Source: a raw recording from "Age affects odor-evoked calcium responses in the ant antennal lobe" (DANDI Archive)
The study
The authors image odour-evoked calcium in the antennal lobe of living clonal raider ants (Ooceraea biroi), comparing young, nurse-like adults (about two weeks old) with older, forager-like adults (about two months old). Ants receive general odorants, alarm pheromones or paraffin oil solvent.

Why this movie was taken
It is one trial of many in that comparison, not chosen for what it shows. An 18-day-old clonal line B worker receives 48% 4-methyl-3-heptanol, an alarm pheromone, triggered from 2.4 to 7.4 s. GCaMP6s (brighter when calcium rises) is in Orco-positive olfactory sensory axons in the glomeruli. Two-photon, right antennal lobe; up is lateral, right is anterior, though the picture may be rotated or mirrored. Top: mean of 4 planes 25-70 µm deep; bottom: 85-130 µm. Left: fluorescence, with separate contrast per row; right: dF/F against the first 3 volumes (dark grey no change, brighter a rise, black a fall). There are 40 volumes, 1.21 s apart, from 0 to 47.18 s; 0.385 µm per pixel. Only 8 of 33 planes are used, so other glomeruli are missed. Planes are aligned in x and y only; depth shifts can cause flicker or mottling, and bleaching slow dimming.

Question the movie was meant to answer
Does calcium in the glomeruli of this young ant change around the odour, and if so where, when and in which direction?

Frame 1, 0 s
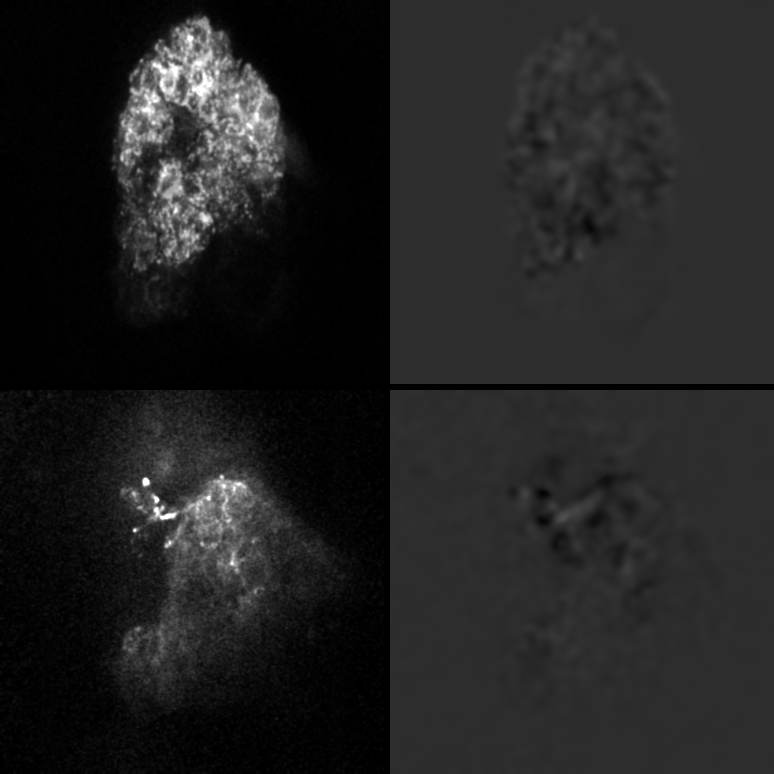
The antennal lobe is at rest here, before the alarm pheromone arrives. It is the ant's first olfactory relay: sensory neurons in the antenna, most of them using odorant receptors paired with the co-receptor Orco, send axons into the brain and end in glomeruli. In insects generally, neurons sharing a receptor converge on the same glomerulus, where they contact projection neurons and local interneurons. Clonal raider ants have roughly 500 glomeruli, and earlier work in this species found that alarm pheromones excite only a few of them. GCaMP6s sits in the sensory axons, so a rise would report calcium entering the terminals as spikes arrive, that is, the lobe's input rather than its output. The trial asks which of a young worker's glomeruli receive that input.

In the shallow planes, the terminals pack into a dense mosaic of small glomeruli, several with brighter rims where axons probably branch over the glomerular surface. Deeper, the signal is weaker, with a few intense strands, probably axon bundles, beside fainter glomeruli. This resting fluorescence reflects indicator amount and axon density as well as calcium. The dF/F shows only fine mixed mottling and paired light-dark edges, which fit noise and slight movement, and no glomerulus stands out as active.

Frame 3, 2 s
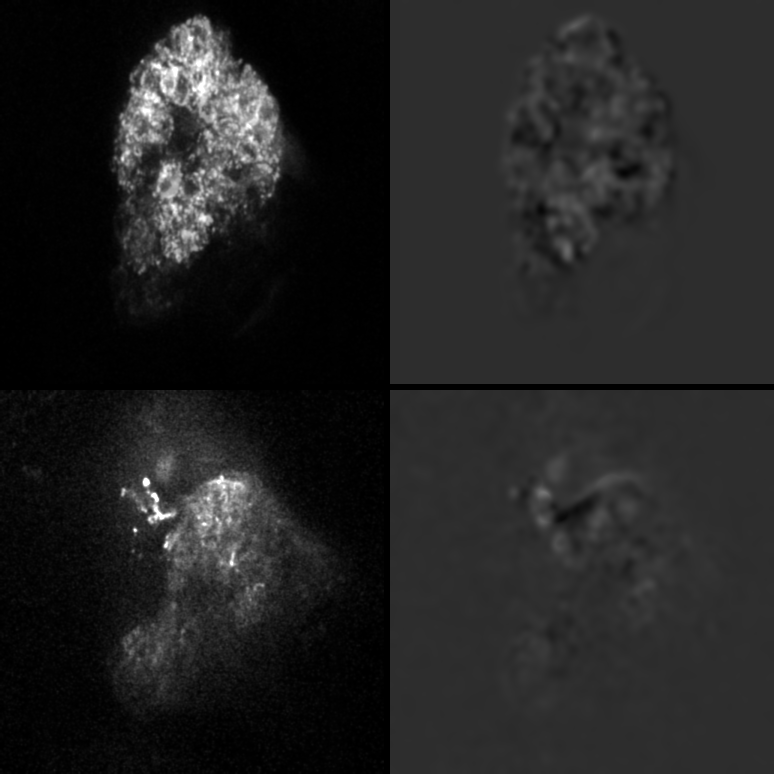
The sensory terminals still show no odour response. This volume falls right at the 2.4 s trigger, and the pheromone must still travel to the antenna, enter the sensilla and bind receptors before spikes can load the terminals with calcium.

What changed is probably the position of the lobe rather than its activity. In the shallow planes, rises and falls are interspersed across neighbouring glomeruli, and they rearrange from one volume to the next instead of building up in one place. Deeper, the edge of the glomerular mass beside the bright axon bundle shows a fall flanked by an arc of rise, reversing its pattern at the start, while the bundle itself looks shorter. Such pairing is expected if tissue slides slightly in depth, perhaps as muscles or haemolymph pulses move the brain. All three volumes so far also define the baseline, so opposite deviations among them are expected. They set the size of fluctuation a real response must exceed.

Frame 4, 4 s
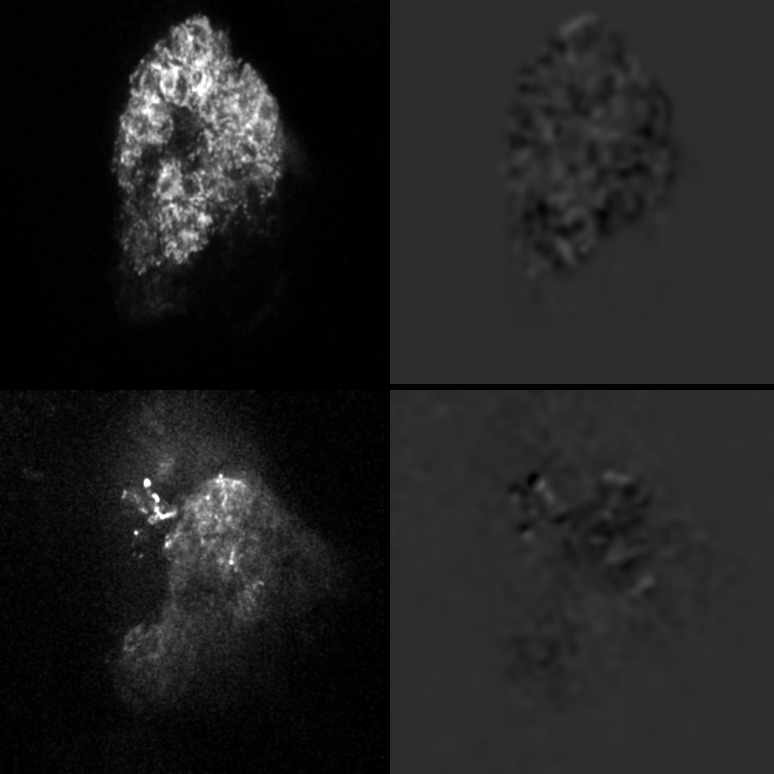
About 1.2 s after the trigger, the sensory terminals in these planes still show no clear calcium rise. In the shallow mosaic, small falls and rises are scattered within and between glomeruli, with falls slightly more common, and no whole glomerulus brightens. The pheromone may still be reaching the antenna, the first calcium entry may be too small for slow GCaMP6s to show, or the responding glomeruli may lie outside the sampled planes.

The deep glomerular mass has turned slightly darker in patches, but this is weak evidence for inhibition. Local GABAergic neurons can reduce calcium in sensory terminals in other insects, yet here the falls sit beside thin rises, and the beads of the bright axon bundle carry paired dark and light edges. That pattern fits a small tissue shift. The long fall and arc along the glomerular edge have also mostly faded, which supports the earlier reading of movement. This is the first volume outside the baseline, so it can be compared with it independently.

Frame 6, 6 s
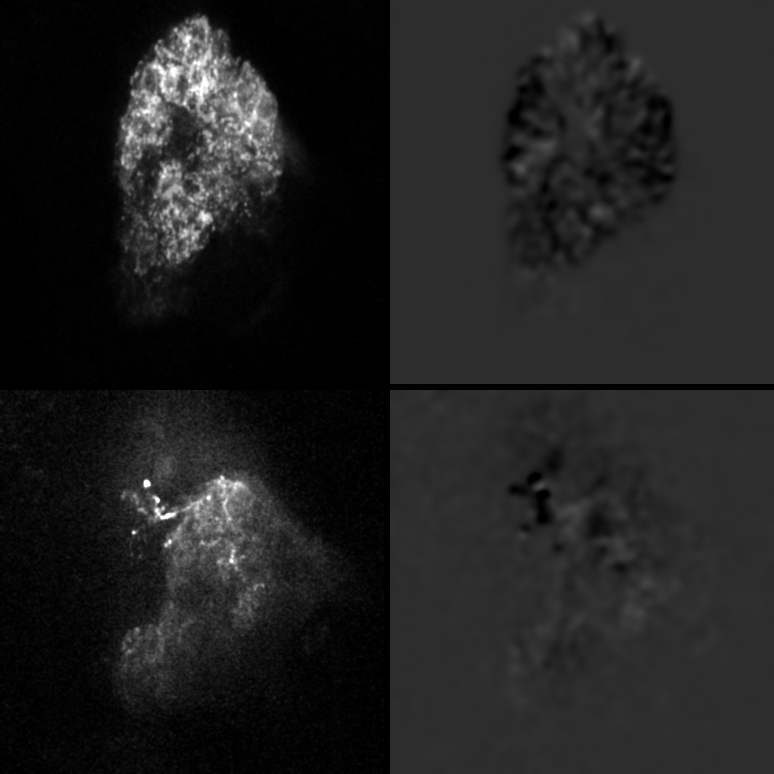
About 3.6 s after the trigger, the sensory terminals still show no broad calcium rise, and the one small site that stands out is a poor candidate for a response. Near the medial margin of the shallow mosaic (if the stated orientation holds), a patch no bigger than a small glomerulus brightened at about 5 s and remains about 14% above baseline. A few activated receptor-neuron terminals could give this, yet the same patch was equally bright at about 1 s, before the trigger, and below baseline at 2 and 4 s. Terminals moving in and out of the imaged planes explain that better than odour.

The falls along both flanks of the shallow lobe are the main change, and are probably not odour inhibition. Both flanks stayed within about 4% of baseline through 5 s, then dropped by about 10% within one volume, while the ring-like glomerular outlines blurred into different texture. Deeper, the axon bundle dims by about 15% as a thin fibre joining it to the glomerular mass, and strands within that mass, come into view. Different axons entering the imaged planes together suggests the lobe moved in depth. Local inhibition remains possible, but this frame cannot separate it from that shift.

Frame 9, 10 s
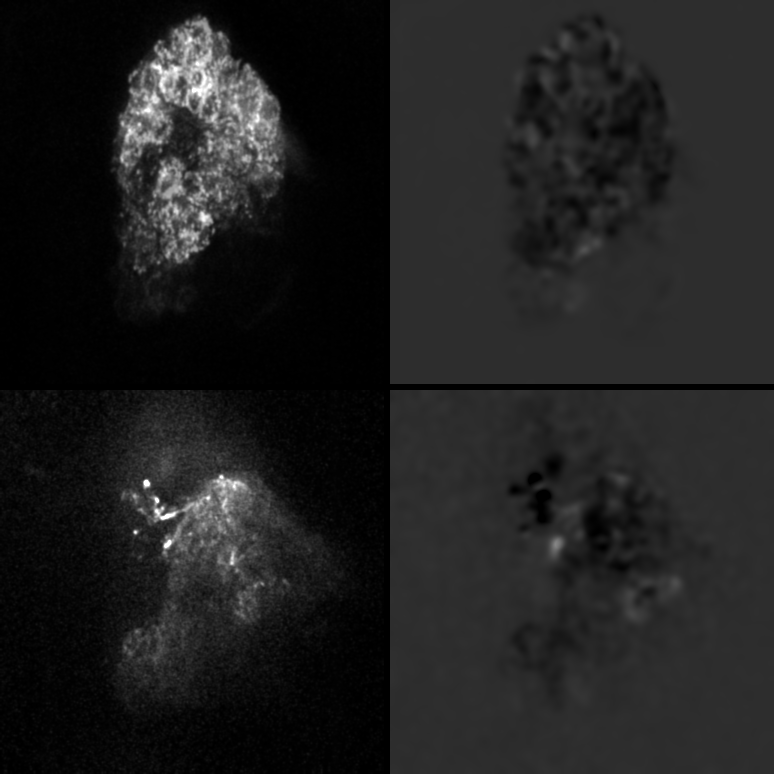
The lobe passes the end of the odour pulse (7.4 s) without a clear calcium rise that fills a glomerulus, although a few small sites now stay bright across volumes. The patch I flagged at the shallow medial margin faded by 8 s. The streak seen there at 8 and 10 s lies further medially, so it does not extend that patch.

Deeper, a ring around a glomerulus at the far side of the mass brightens gradually from 7 s. A short strand beside the axon bundle, visible at rest as a bead, jumps to about 40% above baseline at 8 s. That is the strongest rise so far, and odour-driven axons could produce it. Yet it begins about 6 s after the trigger, and slow GCaMP6s prolongs a response far more than it delays one, so the pheromone would have to reach those receptors late. The ring has a dark centre, the bundle stays dim, and the adjoining glomerular mass darkens.

Much of the shallow pattern also repeats between 8 and 10 s, so the lobe has probably settled at a slightly different depth. The widespread shallow falls could also include bleaching. Inhibition remains possible but unproven. Fading of these sites while the tissue stays still would favour a response.

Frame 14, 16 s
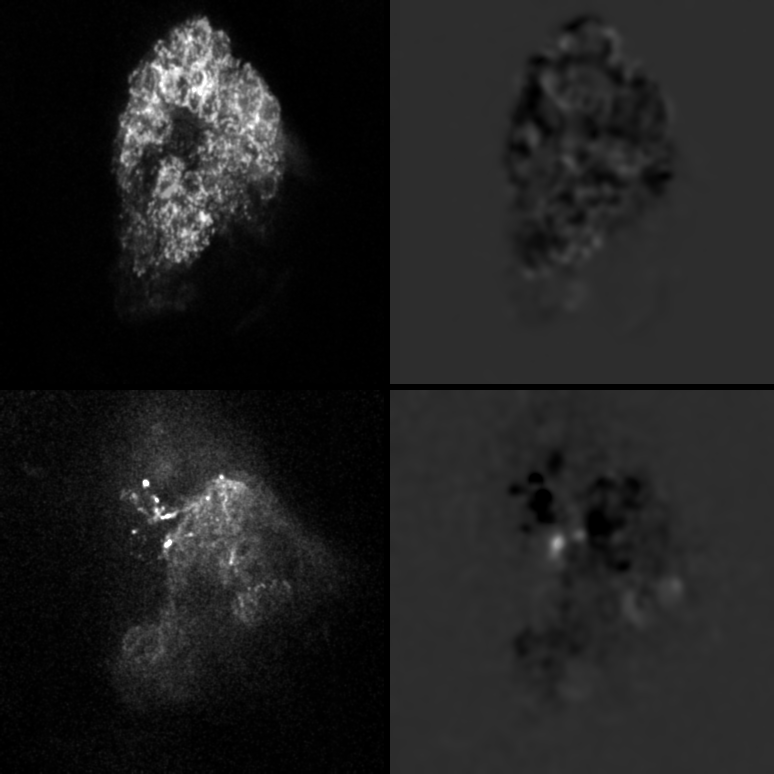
About 8 s after the odour pulse ended, the sensory terminals still show no clear response to the pheromone in the shallow planes. The shallow falls deepen across much of the mosaic at 11 s, ease at 12 s, deepen again at 13 s and partly recover by 16 s. Synchronous inhibition of so many terminals is unlikely to switch this quickly, especially through slow GCaMP6s, and bleaching would not reverse. Depth movement is the better explanation, so I was wrong that the lobe had probably settled by 10 s. The shallow medial streak also drops out at 11 s and partly returns at 16 s as the falls ease, so it follows the lobe's position.

Deeper, the strand beside the axon bundle keeps brightening to about 65% above baseline at 13 s, six seconds after the pulse ended, and has hardly faded by 16 s. Prolonged firing or lingering odour could sustain it, so it remains the best candidate for calcium entry. But so late a peak is hard to tie to the pulse, and the neighbouring bundle remains dim, which fits axons lying at a new depth. The glomerular ring fluctuates and now resolves into two patches as adjoining outlines sharpen, weakening the case that it reports one activated glomerulus.

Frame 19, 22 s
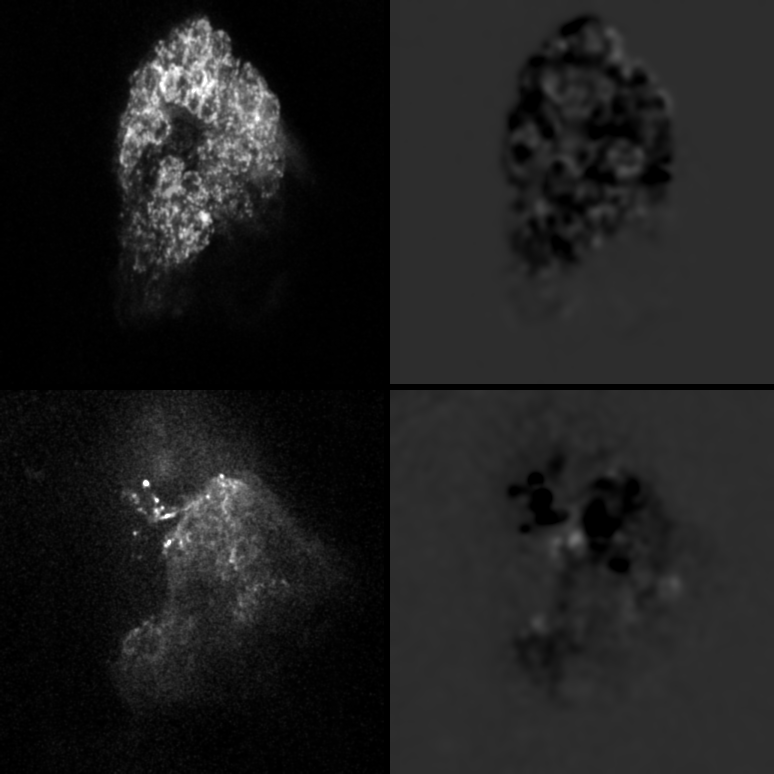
About 15 s after the odour pulse ended, the sensory terminals give no convincing sign of a delayed response. Shallow falls return within one volume at 17 s, then persist and deepen unevenly through 22 s. Their longer duration leaves room for bleaching or reduced terminal calcium, but they outline individual glomeruli rather than filling them. Toward the anterior side, a ring-shaped rise around one glomerulus becomes clearer among these falls. Axons branching over a glomerular surface would produce such a rim if the imaged depth shifted, although weak late activity cannot be excluded.

Deeper, the strand beside the axon bundle fades from about 45% above baseline at 17 s to about 16% at 22 s, while a second spot about 8 µm further into the mass brightens to nearly 30%. I said fading while the tissue stays still would favour a response. The shallow mosaic does repeat closely between these volumes, so some of the fade could be calcium recovery. But one axon dimming as its neighbour brightens looks more like a moving cross-section, and the deep outlines shift too: the beaded outline of the far glomerulus blurs, and a more medial glomerular ring changes shape. The far ring of rise briefly re-forms at 18 s and then weakens to mainly one patch.

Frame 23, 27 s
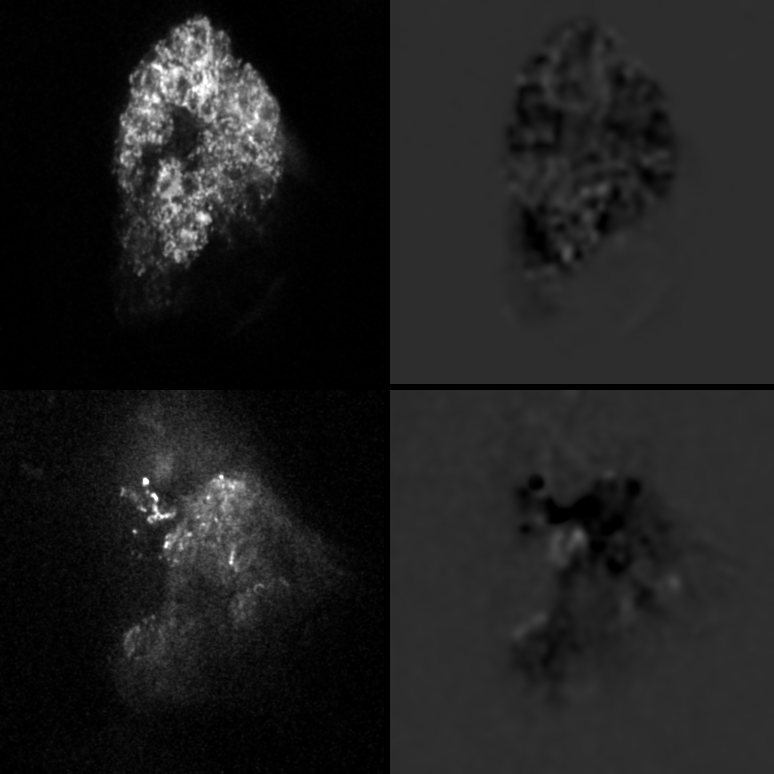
About 20 s after the odour pulse ended, the sensory terminals still show no delayed response to the pheromone. The shallow falls persist to 25 s, then ease across most of the mosaic within one volume at 27 s, as glomerular outlines change. Relief from inhibition would be unlikely to appear so abruptly through slow GCaMP6s, so movement explains this step. The recovery is only partial, however: the lobe goes from about 10% to 7% below baseline, although its pattern now resembles that at 2-4 s. A loss that remains when the tissue lies in a similar position is what bleaching would leave, so bleaching probably adds to the falls. The anterior ring also breaks up by 24 s, so it gives no support for late activity.

Deeper, the fibre linking the axon bundle to the glomerular mass begins to drop out at 23 s, is interrupted by 24 s and is weakest at 27 s, leaving a fall along its path, while a rounded patch of rise broadens just medial to it. The deep axons therefore start to leave their earlier position before the shallow lobe jumps back toward its own, suggesting that the tissue tilts or deforms rather than simply returning. A weak calcium change in that patch remains possible, but its timing matches the shift.

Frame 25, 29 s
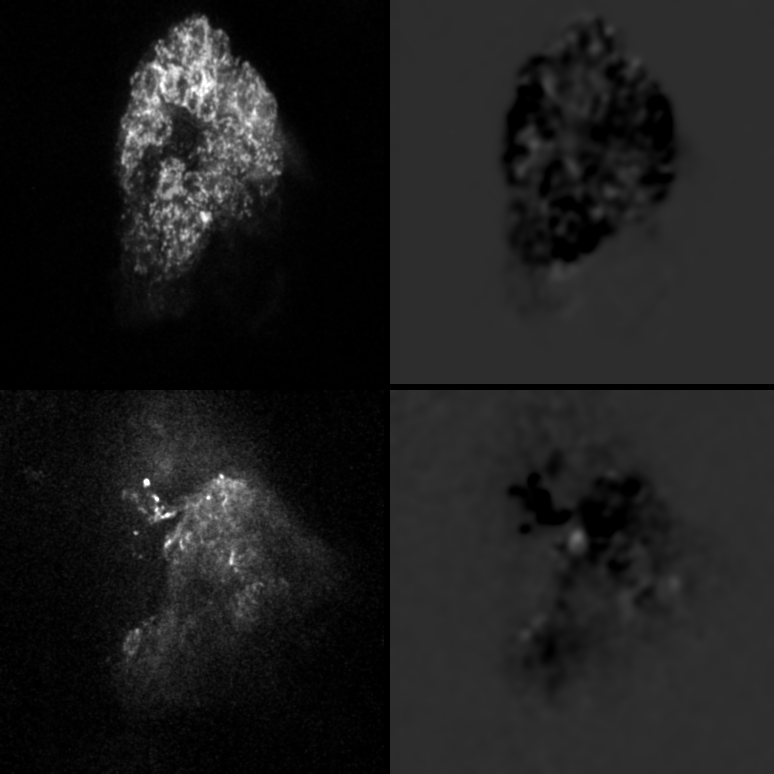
The sensory terminals still show no delayed pheromone response about 22 s after the pulse ended; the lobe has simply moved again. In the shallow planes, falls begin in the medial glomeruli at 28 s, then spread strongly along the anterior and posterior flanks within one volume, taking the lobe to about 15% below baseline, its lowest so far. Inhibition could lower terminal calcium, but here the glomerular outlines also redraw and a thin rise appears just beyond the darkened medial margin, as expected if different axons enter the planes. The partial recovery at 27 s was therefore brief.

Deeper, the axon bundle loses more of its signal while the path linking it to the glomerular mass recovers and its thin fibre is traceable again. Firing changes would hardly dim part of a continuous tract and restore the next part; a tilting or deforming lobe would. The rounded patch of rise contracts to a compact spot in step with this. Weak calcium decay there remains possible, but movement explains it more simply.

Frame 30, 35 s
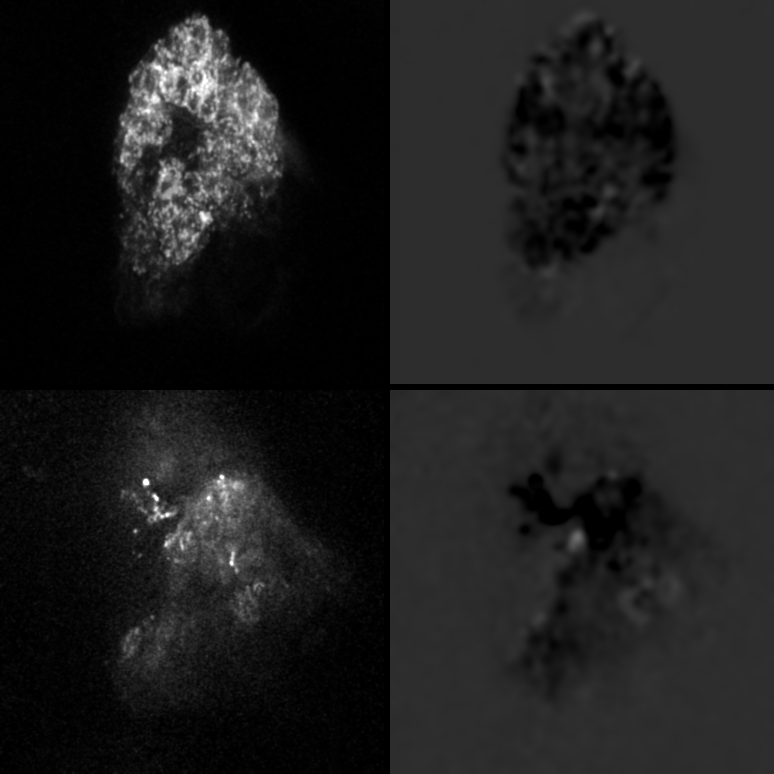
The lobe keeps shifting, and about 28 s after the pulse ended its sensory terminals still show no pheromone response. In the shallow planes, the falls ease by 31 s, return strongly along the anterior and posterior flanks at 34 s, and partly lift again at 35 s. The 34 s flank pattern resembles that at 29 s, including a paler strip just inside the posterior edge. Tissue revisiting a similar position would do this, perhaps driven by muscles or haemolymph; repeated inhibition of the same terminals is possible but less likely.

Deeper, the path from the axon bundle to the glomerular mass loses signal again, so its recovery at 29 s was brief. The compact spot of rise beside it persists. On the anterior side, a ring of rise re-forms by 34-35 s as one glomerulus's outline sharpens. Its centre does not fill, which favours rim axons coming into the planes over calcium entry, though weak late activity cannot be excluded.

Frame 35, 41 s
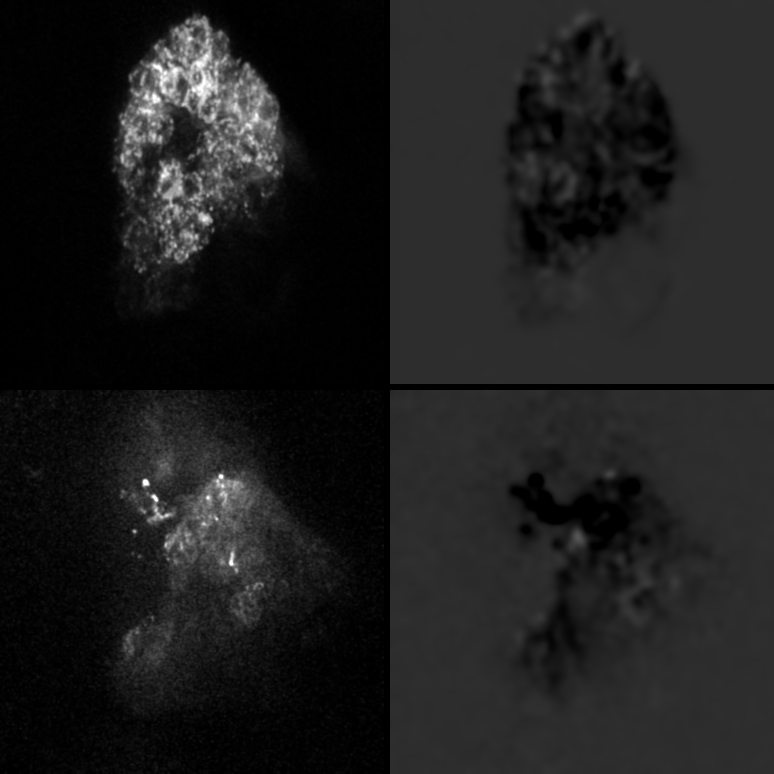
The lobe appears to rock between two positions, and about 34 s after the pulse ended its sensory terminals still show no pheromone response. At 36-38 s, a few posterior glomeruli in the shallow planes return to baseline or slightly above it, while terminals medial to them stay low. By 39-40 s that patch breaks up and falls spread along both flanks, then much of the earlier pattern returns at 41 s.

The deep axons switch in step. The path from the axon bundle to the glomerular mass regains signal at 39-40 s and loses it again at 41 s, while the compact spot beside it strengthens and then weakens. The anterior ring does the opposite, fading and partly re-forming. Spontaneous activity could brighten some terminals, but such reversible exchange across depths better fits tissue movement, perhaps muscle-driven. The bundle itself stays low throughout, so a lasting displacement or some bleaching may lie beneath the rocking.

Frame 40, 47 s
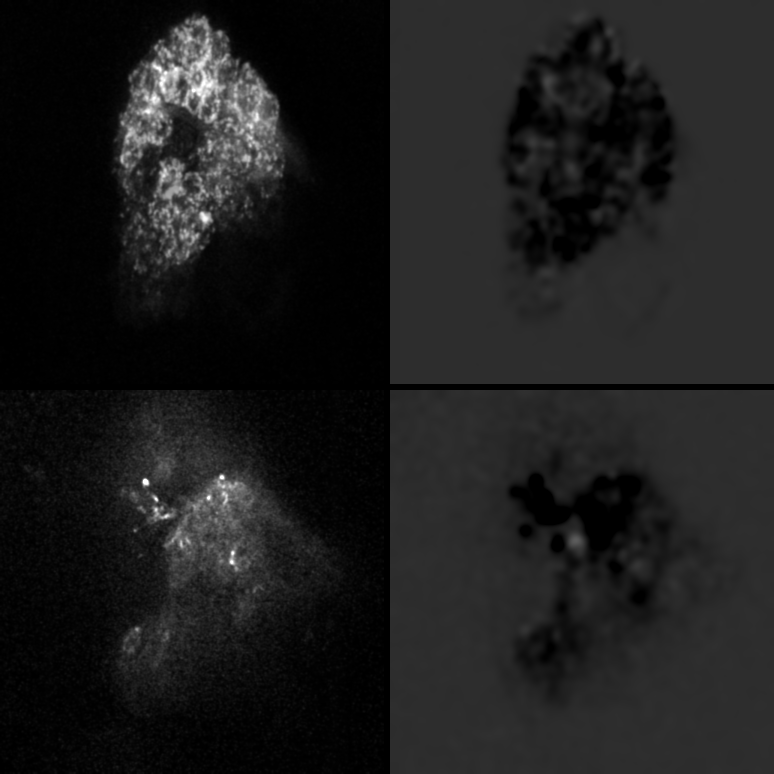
The lobe is still moving as recording ends, and about 40 s after the pulse its sensory terminals show no pheromone response. In the shallow planes, falls spread at 44 s, ease at 45 s and deepen again by 46-47 s, too reversibly for bleaching alone. Deeper, the path from the axon bundle is faint at 44-45 s and its thin fibre comes back at 46-47 s, as the shallow falls deepen. The two depths therefore still switch roughly together, as tissue rocking between two positions would make them. The compact spot beside the bundle stays moderately bright, and the anterior glomerular ring is gone. Rocking is not the whole story, because the deep axons never regain their early arrangement, so the lobe has probably also shifted or deformed more lastingly.

Across the trial, no glomerulus in these planes filled with a rise tied to the odour. Shallow terminals end about 17% below baseline and the bundle about 40% below. A slow dimming underlies the reversible swings, so bleaching probably contributes substantially alongside displacement; inhibition is unproven. A weak response masked by movement, or one in unsampled glomeruli, remains possible, so this trial does not show that the young ant failed to detect the pheromone.

